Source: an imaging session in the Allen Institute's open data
# A fading cell, a shifting brain, and rewards that no neuron earned

In this session a mouse was meant to earn water by activating one cell in her motor cortex. She collected 63 rewards in 84 trials, including the first 30 in a row, and nearly all of the 22 recorded cells changed brightness around the reward. It looks like a circuit in command of its task.

It almost certainly was not. None of the cells showed the clear, sharp flashes that mark bursts of spikes. Random flicker in the light from the chosen cell delivered the water, and that cell faded by a fifth while being rewarded for brightening. Two other things stand out. The cortex slid about two micrometres when the mouse drank, and often stayed there until the spout left her mouth, in one case for 22 seconds. And several cells brightened or dimmed over minutes, for reasons that measured movement does not explain.

## The circuit and the task

Layer 2/3 of motor cortex is a network of interconnected neurons that can change quickly with learning. A brain-computer interface tests this by making reward depend on one of them, the conditioned cell. In other work on this task, mice with a calcium indicator raised that cell's activity within minutes, more than the activity of its neighbours. Their success rate rose by 23% on average by the fortieth trial, and local connections changed (bioRxiv preprint, 2026, PMC12991118).

Here the animal was a head-fixed, six-month-old female. The cells lay 120 µm deep in primary motor cortex, near the top of layer 2/3, and were imaged 58 times a second for about 3 minutes of rest and 17 minutes of task. The mouse carried the gene-editing enzyme Cas9, which reports nothing about activity. The records name no fluorescent indicator, edited gene or cell type, and do not say how much training she had. "Cell" below means one of 22 regions picked by the experimenter, including any light from the surrounding tissue.

Each trial began with a tone. Whenever the conditioned cell's brightness exceeded a threshold, a spout moved toward the mouth, faster for a brighter signal. If it covered 7 mm within 10 seconds, a lick released water. The spout stayed for at least 3 more seconds and then withdrew, about 0.7 seconds before the next tone. After a reward, withdrawal also waited for the cell to be briefly dim.

The spout's drive signal followed the designated cell (correlation 0.51, against at most 0.09 for any other), which confirms its identity and aligns imaging with behaviour to within a few hundredths of a second. All numbers below come from this one session unless another study is named.

## 1. The cells glow but show no clear firing

A neuron carrying a working calcium indicator gives a lopsided signal: abrupt rises and slower decays above a quiet floor. These cells went down as readily as up. Together they made 210 calcium-shaped upward excursions larger than 30% of their brightness during the task, and 221 downward ones.

Most of the fluctuation was the graininess of light itself. Brightness jumped by about 20% from one frame to the next, and this flicker made up 92% of the variance in the median cell. It was independent between cells, and its variance grew in proportion to each cell's brightness (correlation 0.94), as expected when few photons are counted.

Large bursts could not have hidden in it. Once movement and fluctuations shared between cells were discounted, no cell produced a calcium-shaped event above about 35%. A 50% event decaying over half a second would have passed that mark 99% of the time. Smaller events remain possible: ten rises fell between 30 and 35%, outnumbering dips of that size, though they did not share a convincing shape.

It is unlikely that 22 hand-picked neurons in an awake motor cortex all stayed silent. More probably their fluorescence was not reporting spikes. The label may have been a static marker, a sensor for something slower, or a calcium indicator that was working poorly or read through the wrong colour channel. The records list a red detector, but that cannot settle the matter.

## 2. Flicker moved the spout

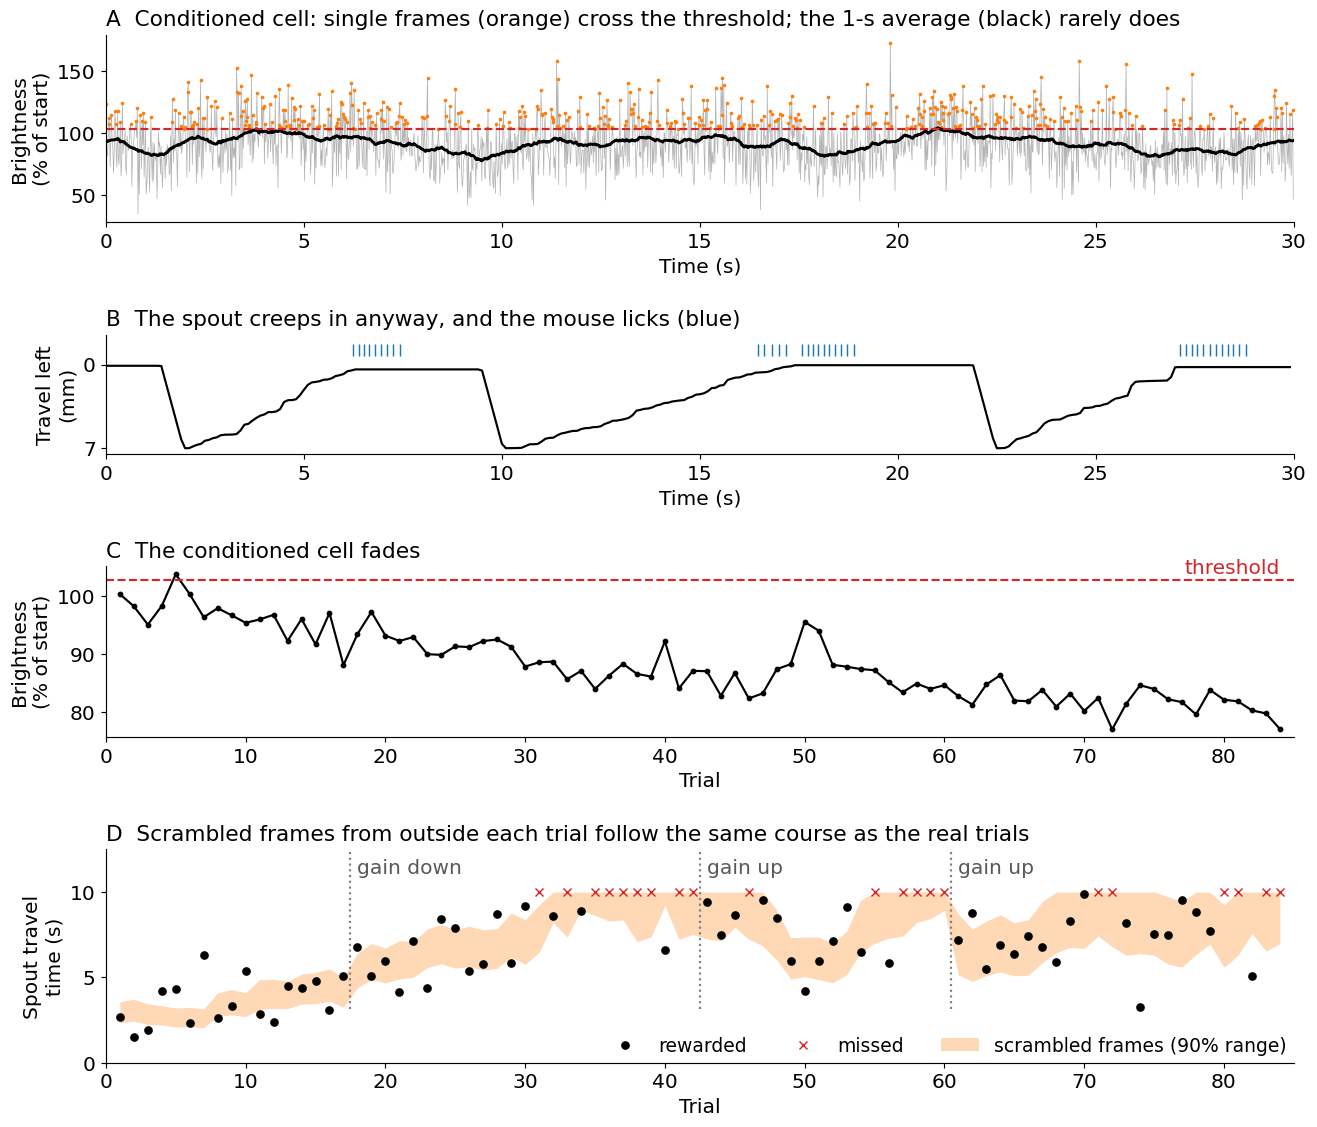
The threshold sat just above the conditioned cell's resting brightness, well inside its flicker (panel A). A frame that happened to be bright pushed the spout forward, and a dim frame never pulled it back. The apparatus was therefore a ratchet, turning random variation into steady approach (panel B). A small standing voltage in the drive added about a tenth of the travel.

Replaying the recorded signal through this rule gave 65 successes, close to the real 63. Averaging the same signal over one second, which removes flicker but would keep a sustained burst, left one success.

Nothing that happened specifically during trials was needed. Frames drawn at random from the surrounding minute, leaving out the trial itself, reproduced the course of the session (panel D). They predicted travel times with a correlation of 0.79 and a mean of 7.0 seconds, against the real 7.1, counting misses as 10 seconds. Real trials were more variable, and succeeded less often than the 74 expected from scrambled frames.

Even the resting cell would have won. Its signal from before the task began completed the journey in every stretch tested, in a median of 3.4 seconds. The first 17 real trials took 3.3 seconds.

## 3. The conditioned cell faded while it was being rewarded

Between the first and last 100 seconds of the task, the conditioned cell dimmed by 19% (panel C). This was the largest fall among the 22 cells. The median cell brightened by 3%, which rules out bleaching of the whole field, and discounting measured movement left a fall of 18%.

As the cell sank, the share of its frames above threshold fell from 41% in the first ten trials to 12% in the last ten. Successful trials lengthened from 3.0 to 7.6 seconds. The cell was only 0.3% brighter during trials than between them, and its brightness in the second before the spout arrived did not grow relative to its baseline.

The experimenter changed the gain, the spout speed produced by a given brightness, three times. It was cut by 22% at trial 18, and the mouse later missed 9 of trials 31 to 42. At the original gain the same signal would not have missed until trial 46. The gain was nearly restored at trial 43, and raised to 1.7 times its starting value at trial 61. She then won 18 of the last 24 trials, of which the original gain would have given her four. A simulated cell that kept its starting brightness won all 84.

The slump and recovery could pass for discouragement followed by relearning, but fading and gain are enough to explain them. This is no evidence that the circuit could not learn. Reinforcement needs reward to depend on something the brain controls, and here it hardly did.

## 4. From second to second, cells follow their position under the microscope

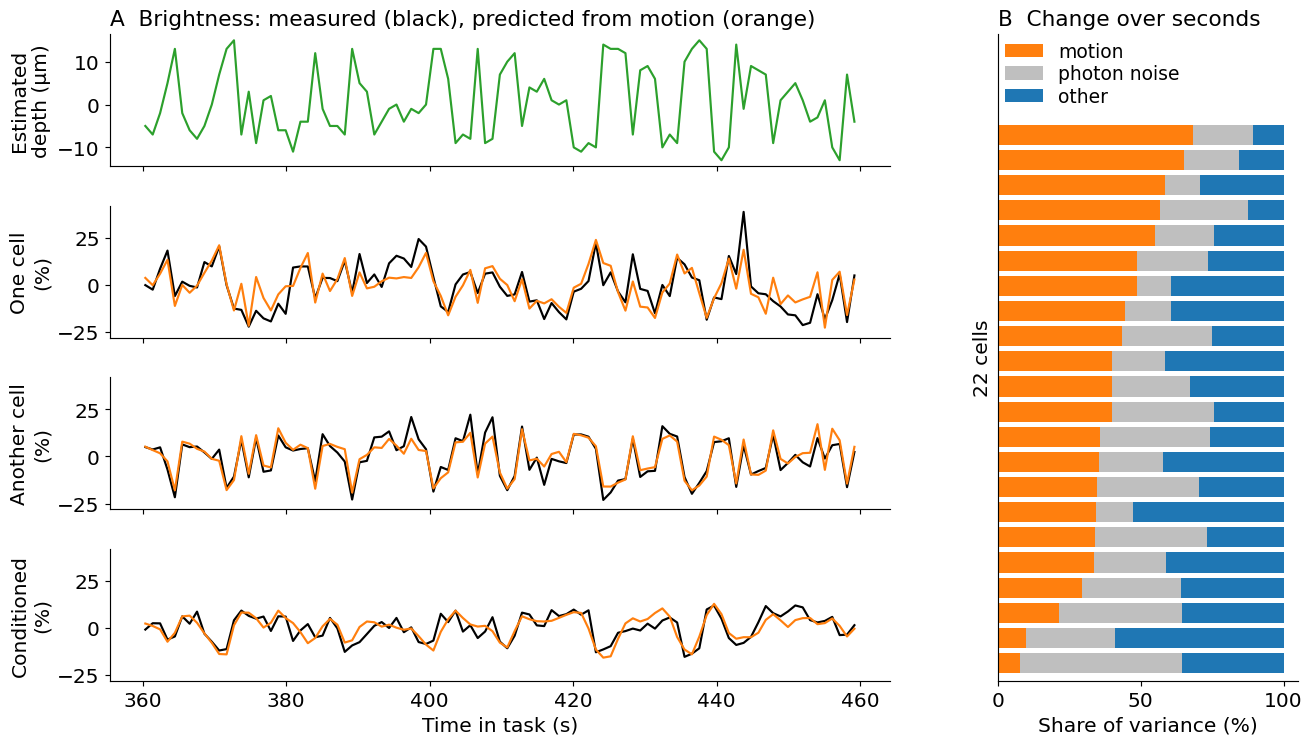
Averaged over a second, the median cell still varied by about 5.5%, and cells varied together. Some pairs rose in step (correlations up to 0.77) and others were opposed (down to −0.53). Two shared patterns held 81% of the variation beyond flicker, and the same pairings appeared at rest (similarity 0.89). This resembles a circuit with stable, competing groups of neurons.

Position is the better explanation. The microscope's estimates of tissue movement predicted 40% of the median cell's variance in stretches of time held out from the fit, with a range of 8 to 68% (panel B). That is 55% of what flicker left unexplained. Sideways position alone predicted 34% and depth alone 19%, while the same estimates shifted in time predicted nothing. One cell can slide into its measuring outline, or into focus, as another slides out, so a single movement can create both partners and opponents.

Part of this came from the instrument. It updated its estimate of position about once a second, and brightness stepped at those instants, by about 3.6% against 1.3% midway between them. Estimated depth had a standard deviation of 5 µm and tended to swing back and forth every 6 to 7 seconds. The swings were largest during the first run of misses (7.1 µm, the stretch shown in panel A), but not raised during the second (4.1 µm). They could reflect a restless mouse, an automatic correction overshooting, or both.

## 5. The cortex shifts with drinking and returns when the spout leaves

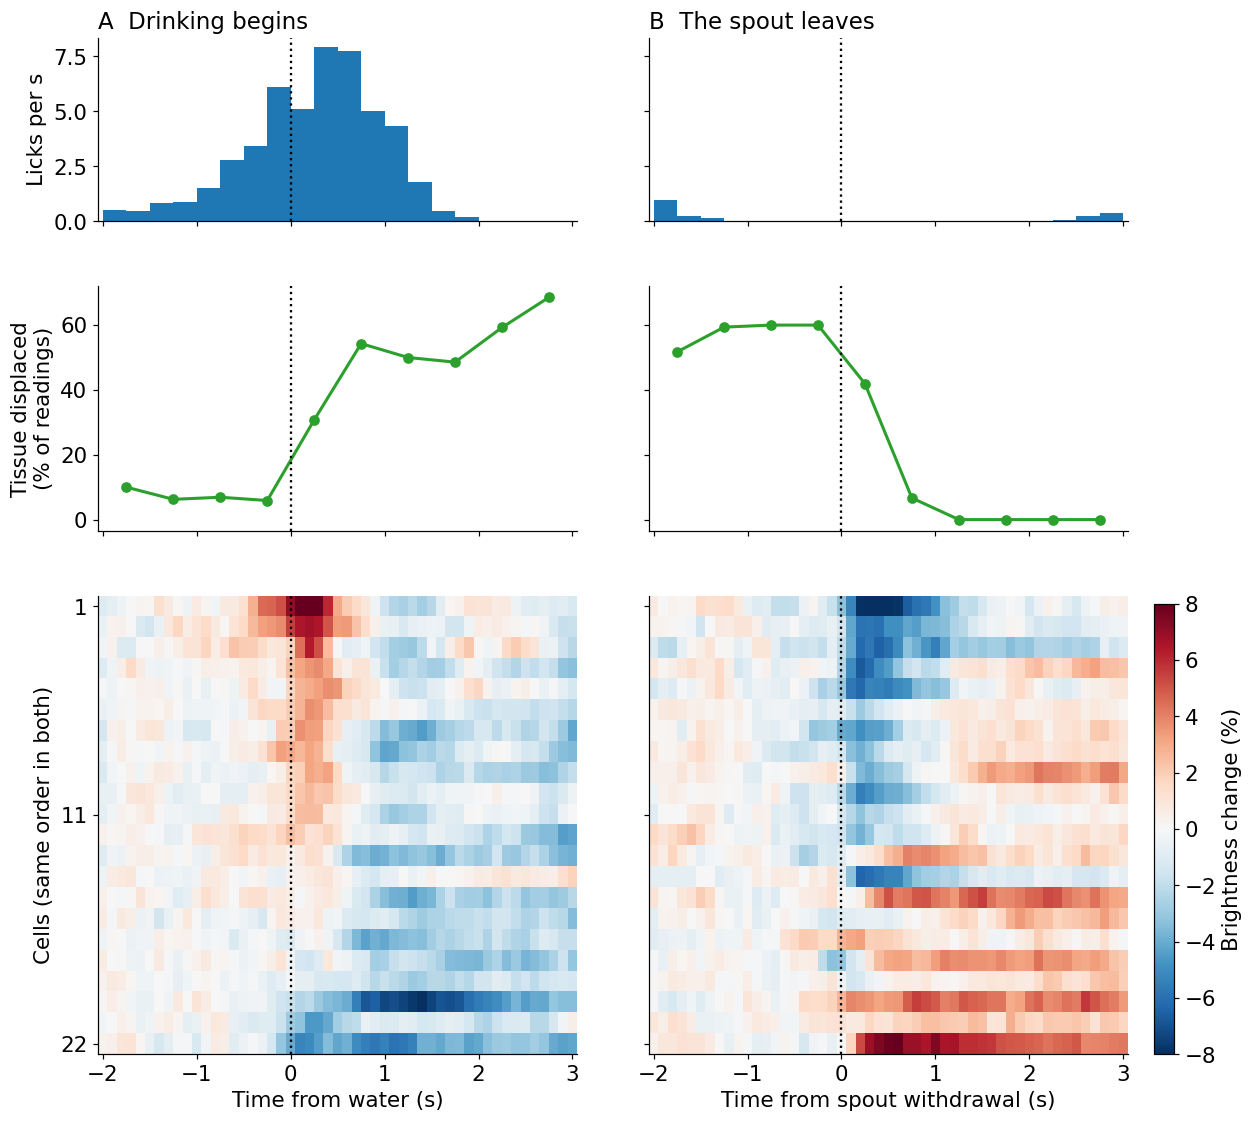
Around each reward the tissue tended to slide sideways. It was displaced in 9% of position readings shortly before water and in 56% of those 0.5 to 3 seconds after. The mean shift was about 1.7 µm on the microscope's nominal scale, at least twice the largest obtained with shuffled timing. Individual shifts usually registered as one coarse step of about 3.6 µm.

Licking is a known cause of brain movement (Journal of Physiology, 2020, PMC7318612). The surprise is that this shift outlasted it. Tongue contacts ended a median of 1.2 seconds after water, yet the tissue stayed displaced until the spout withdrew, typically at 3.4 seconds. Between 1.2 and 3 seconds after withdrawal, none of 103 readings showed displacement.

On 40 trials the tissue was displaced 2 seconds after water. On all 40 its return was registered between 0.3 seconds before and 1.8 seconds after withdrawal began, with a median of 0.9 seconds after, about one reading later. Seven of these trials separate withdrawal from a simple timer, because the spout lingered for more than 4.2 seconds, in two cases for 9 and 22. During the longest wait the conditioned cell was 10% brighter than in the surrounding period, so the displacement may have prolonged that wait. Three other waits of 6 to 10 seconds came without any lasting shift.

Water was not strictly required: the tissue was displaced on four of the ten missed trials with vigorous dry licking. Nor was the shift inevitable, since 20 of the 63 rewards produced none that could be detected. About a fifth of all displaced readings came away from any licking, mostly during the first run of misses.

My guess is that the mouse holds her jaw or face in a drinking posture for as long as the spout is at her mouth, and that this load moves the brain or the skull slightly. Direct pressure from the spout is another possibility. Either way, the end of licking did not mean that the tissue was back at rest.

## 6. The reward response has a mirror image

Of the 22 cells, 21 changed around reward more than at shuffled times (p < 0.01 each), with a median peak of 4%. In the first half second, 17 cells brightened and five dimmed, over a range from +8.6% to −4.6%. The pattern repeated across alternate trials (correlation 0.81). One to three seconds after water, nearly all cells were slightly dimmer than before, by a median of 2%.

When the spout withdrew, the early pattern reversed (bottom row of the figure). Most cells that had brightened at water now dimmed, and those that had dimmed tended to brighten, with a correlation across cells of −0.81. The reversal was abrupt, beginning within about a tenth of a second of the spout starting to leave and well before the next tone. Withdrawal after missed trials did not produce it. Tissue shifts far from any reward produced a pattern resembling the reward response (correlation 0.62).

A movement out and back is the likely explanation. Cells slide relative to their measuring outlines, the microscope catches up within about a second, and the return creates the opposite error. Discounting movement and shared fluctuations reduced the median peak to 1.5%, little more than the 1.1% found at shuffled times.

About six cells kept a statistically detectable remainder. It could be activity, but it could also be movement too fast for the position readings, or changing blood volume. In other work, cortical neurons carrying a marker insensitive to activity still changed by about 1% on average when mice began to run, an effect attributed to blood absorbing light (Yogesh and colleagues, eLife, 2025, PMC12119086).

The tone gave no detectable response in any cell on the 20 trials that followed a miss, when no drinking came before it. The conditioned cell did brighten by 3.4% at trial starts that followed a reward, just after the tissue had returned, but not at those that followed a miss (−0.7%).

## 7. The mouse is licking before the water comes

The mouse stayed engaged throughout. On 58 of 63 rewarded trials her tongue touched the spout before it had finished travelling, with a median lead of half a second. She licked about six times a second and collected every available reward within 0.4 seconds.

First contact came anywhere from 1.6 to 11.3 seconds after the tone, but at a consistent place: with a median of 0.7 mm of travel left, and between 0.5 and 0.9 mm on half the trials. On the ten misses where the spout stopped within 1 mm of its goal, she made 10 to 15 contacts, much like the average of 12 on rewarded trials. On the eleven where it stopped farther away, she made at most three.

A full bout of licking therefore needed only a reachable spout, and the place of first contact probably just marks the reach of her tongue. Licks into empty air were not recorded, so she may have sensed the spout's approach or may have been licking well before it came.

The cells gave little warning of these actions. Across 79 licking bouts, four cells changed between 2 and 0.5 seconds before first contact, by at most 2.5%. Only one or two still did after movement and shared fluctuations were discounted. Given the missing spike signals, this says little about whether the neurons were preparing the movement. The mouse sat in a tube, so the effects of running could not be examined.

## 8. Some cells brighten or dim over minutes

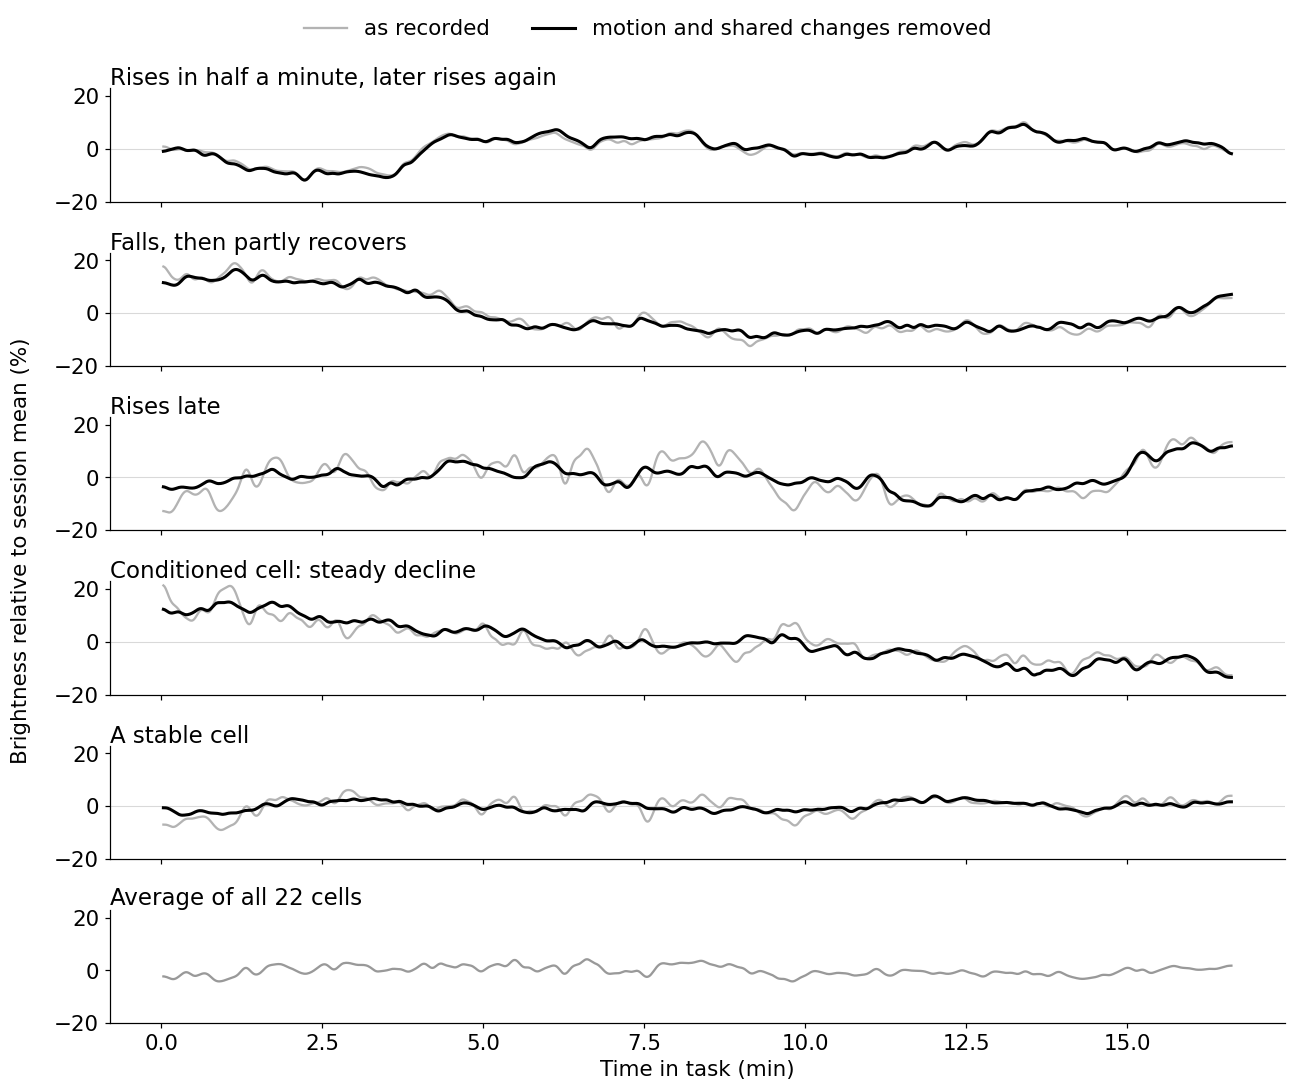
The strongest candidate for a signal from inside the cells is slow. In half-minute averages, the median cell ranged over 12% of its brightness, against about 5% expected from flicker and second-to-second fluctuations. Six of the 22 ranged over more than 15%, both before and after movement and the shared second-to-second patterns were discounted.

One cell, among the least sensitive to movement, dimmed early and then brightened by 13% within about 25 seconds, four minutes into the task. It stayed bright for roughly four minutes, relaxed, and rose again near minute 13. Another fell by 15% over about 100 seconds and partly recovered ten minutes later. A third rose by 16 to 18% in under a minute near the end. Because these changes ran in both directions, the average of all cells stayed within a range of 6%. They did not reliably follow the rate of reward: one cell in 22 passed a test that one would pass by chance.

Much of the slow change was not private. Two shared patterns held 72% of it, against 57% when the cells' time courses were shifted against each other. The late riser was joined by another cell that rose 17% over the same two minutes. A little after nine minutes, six cells dimmed together by 10 to 20%. The pattern across cells matched that of the 22-second displacement (correlation 0.84), so this event was probably mechanical. Slow warping of tissue or changes in overlying vessels could lie behind others.

Neurons do have chemistry on this timescale. In other work, stimulating noradrenaline fibres for 5 to 10 seconds activated the enzyme protein kinase A for minutes in individual cortical neurons (iScience, 2020, PMC7645030). If the label here senses an internal messenger, these traces would mean that some cells in one patch of cortex pass through long-lasting states that others do not share. That is a guess, and testing it would need the label's identity and a second, inert colour in the same cells.

## What the session shows

Three processes set the brightness of these cells. Photon flicker dominated from frame to frame and moved the spout. Position was the largest influence over seconds and tied the cells to drinking. An unidentified, partly cell-specific process acted over minutes. It dimmed the conditioned cell and, together with the experimenter's changes of gain, decided when the mouse failed. The firing of this motor circuit, and whatever it may have learned, remained out of view.

